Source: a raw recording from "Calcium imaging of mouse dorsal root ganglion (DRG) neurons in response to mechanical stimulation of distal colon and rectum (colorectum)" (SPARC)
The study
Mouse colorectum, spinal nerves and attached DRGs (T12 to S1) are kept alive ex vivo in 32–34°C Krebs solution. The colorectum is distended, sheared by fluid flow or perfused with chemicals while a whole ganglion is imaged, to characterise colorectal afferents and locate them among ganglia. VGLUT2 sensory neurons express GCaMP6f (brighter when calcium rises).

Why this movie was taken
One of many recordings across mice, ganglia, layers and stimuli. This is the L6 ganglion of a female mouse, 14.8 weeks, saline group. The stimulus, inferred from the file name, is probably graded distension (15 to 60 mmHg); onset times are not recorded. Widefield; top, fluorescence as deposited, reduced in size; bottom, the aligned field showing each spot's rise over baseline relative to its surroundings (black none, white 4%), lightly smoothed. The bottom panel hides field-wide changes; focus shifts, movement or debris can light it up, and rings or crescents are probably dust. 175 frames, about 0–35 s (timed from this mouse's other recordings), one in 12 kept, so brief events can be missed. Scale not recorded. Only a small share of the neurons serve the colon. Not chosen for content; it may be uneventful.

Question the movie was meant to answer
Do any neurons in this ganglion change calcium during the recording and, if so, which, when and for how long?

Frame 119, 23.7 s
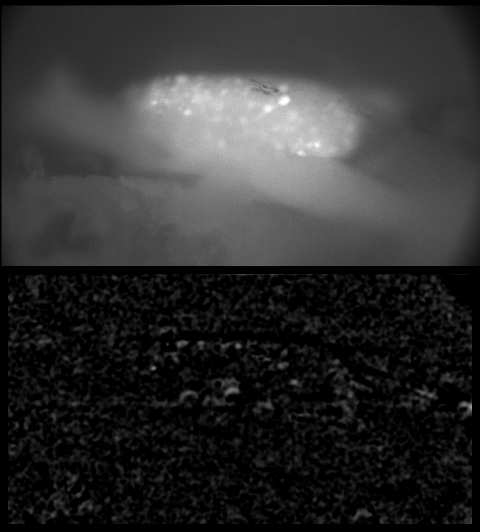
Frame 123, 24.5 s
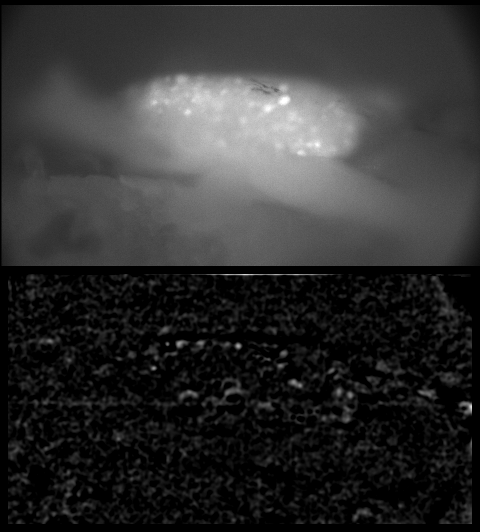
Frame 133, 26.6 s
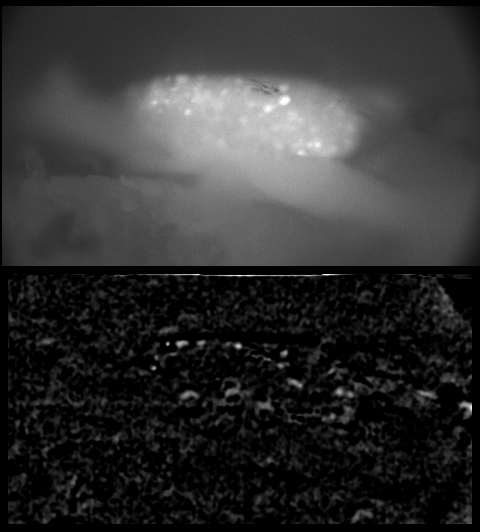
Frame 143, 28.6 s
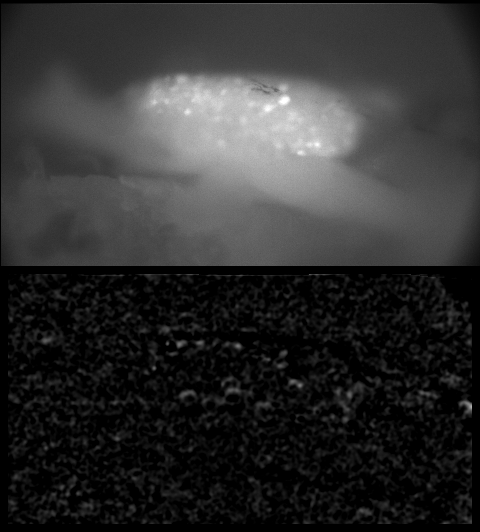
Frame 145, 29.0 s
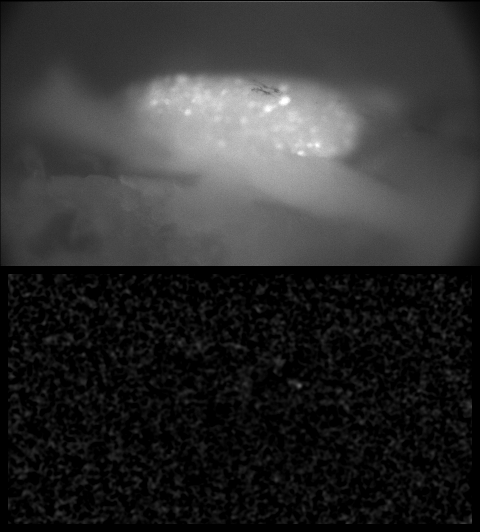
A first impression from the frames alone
Compact soma follows the three smaller pulls but is silent in the largest, with no leftover calcium when it returns to view. Frames: it rises 2-3% in pulls 1-3, peaks near 3% just before the third release, then is dark during pull 4. New point: when the ganglion returns at about 28.6-29.0 s, its site shows no spot. After pulls 2 and 3 its signal took 0.4-0.6 s to halve and was still 0.6% about 1.2 s after release. A cell that had fired throughout pull 4 but was hidden by defocus should therefore have shown decaying calcium at 28.8-29.0 s. Inference: this favours real silence, or at least silence late in the step. Colorectal distension afferents normally encode rising pressure, so a preference for low steps would be unusual. Fatigue after three steps, spike failure on a stretched nerve, or failure of spikes to invade the soma are options.

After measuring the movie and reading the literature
Gut-sensing neuron drops out during strongest stretch
One gut-sensing nerve cell lit up during three successive stretches of the bowel, then showed at most a brief flash at the start of the fourth and largest one; in a second run it faded even earlier, so a simple preference for gentle pressure is unlikely, but tiring and an effect of the strong pull cannot yet be told apart.

What could not be tested comes first. Step size and step order rise together in both distension runs, so the cause of the silence cannot be settled here, and no axon was recorded. This is one neuron in one mouse, seen in two distension runs.

A small sensory neuron in an L6 ganglion, probably one that senses stretch and flow in the colorectum, brightened during three successive pulls and then had no sustained response in the fourth and largest. The published protocol is four 5 s steps of 15 to 60 mmHg; the displacement pattern fits it, though pressure was not recorded with this file.

On the raw panel, frame by frame, the cell rose 2.5, 3.2 and 2.6% in steps 1-3 and 0.0% in frames 122-142, resting noise 0.23%; with whole-ganglion registration the last figure is 0.22%. The first reader feared defocus. The texture around the cell stayed sharp, no displaced spot was found, and artificial responses down to a quarter of normal were recovered from the step 4 frames. Cell D was followed through the same step at 2.1%. Averaging or display scaling cannot explain a zero found in single raw frames, but keeping one frame in twelve could hide isolated spikes. One correction: the cell flashed at step 4 onset, more than at any of 400 random sites. The frame is moving and the flash did not recur in the second run, so it is tentative.

In the second distension run, at another focal plane, the cell responded clearly only to the first step. The loss therefore came earlier, which argues against a fixed pressure ceiling and favours run-down with use. The cell is dim in that plane and no injection test was run there. In both flow runs it was quiet late while other cells went on, but flow timing is unknown.

Several measurements go the other way. The cell did not weaken over steps 1-3; its second bout in one flow run was the larger; D did not weaken in the main run and in the second was lost only at step 4; B and E did not run down in the second flow run. Step 4 was below step 1 in 7 of 8 cell-runs, which fits fatigue and strong stretch equally. I put run-down at about 50% and stretch- or intensity-driven silencing at about 30%.

Run-down of colonic afferents on repeated distension is known from whole-nerve recordings (PMC4220011). What is left as new is a faster, near-complete loss in one identified cell. The method paper's classes, in the passages read, do not include such a dropout; its figures could not be seen.

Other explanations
1. Strong stretch or intense drive silences it (conduction block in the pulled nerve, depolarisation block, failure to invade the soma), about 30%. For: abrupt loss at the largest displacement (about 6 panel px against 2 at step 3) after an onset flash; in lyr2_2 D loses its sustained signal only at step 4 (-0.13%, after 0.89% at onset) and B is 0.14% after 0.68% at onset. Focus at D was not tested there. Against: C is already lost at lyr2_2 steps 2-3, where tissue shifts 1-3 px.
2. Fixed preference for low pressure, about 5%. Against: the dropout step differs between the two runs (n = 2 runs).
3. Axial shift of this soma out of focus, about 10%. For: mild focal change in step 4; neighbours' sharpness does not prove the focus of this one soma. Against: neighbouring texture stays sharp, flash seen at nearly full displacement, no leftover calcium on return.
4. Registration, baseline or other artefact, about 5%. Raw-panel traces under two registrations and the injection test speak against it.
Separately, the frame-119 flash being a movement artefact: about 25%.

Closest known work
Nearest: PMC4220011 (opened, passages read): mouse colonic splanchnic whole-nerve responses to repeated 80 mmHg, 60 s distensions run down over the second and third repeats, then stabilise; run-down is greater without NaV1.9; desensitisation is called typical of repeat colorectal distension. Same: decline with repetition in colonic afferents. Differs: whole nerve, long strong repeats about 9-10 min apart, partial decline. Left as new: near-complete loss in one identified L6 soma within a series of 5 s steps.
PMC6513768 (opened, passages): same lab and stimulus, 791 afferents; low-threshold class defined as responding to all four pressures. No dropout in the passages returned.
PMC7991386 (opened in part): same method, classes as above.
PMC13254814 (opened, passages): bladder afferents that rise or plateau with pressure, plus rare constitutively firing units inhibited by noxious filling. Differs: organ and baseline firing.
PMC9847955 (opened, passages): spike failure in DRG, especially C fibres under GABA. Differs: not distension.
PMC3791392 (opened): the passages returned were not informative.
PMC4686302 (not opened, abstract opening only): model of spike propagation through the C-fibre T-junction.

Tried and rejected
Gross in-plane defocus (local sharpness, correlation, injection: not supported). Displaced spot (±3 px search: not found). Frame-119 flash as ordinary movement noise (0 of 400 random sites as large; bright-soma null not run). Fixed pressure ceiling (repeat run loses C at a lower step). L2 distension movie as replicate: dust crescents and movement-following traces, not re-registered, not scored; by eye one site (270,76) is active in all four steps, which does not support a general dropout. Not run: injection in lyr2_2, focus test at D in lyr2_2. Not available: full-rate frames, other step orders.

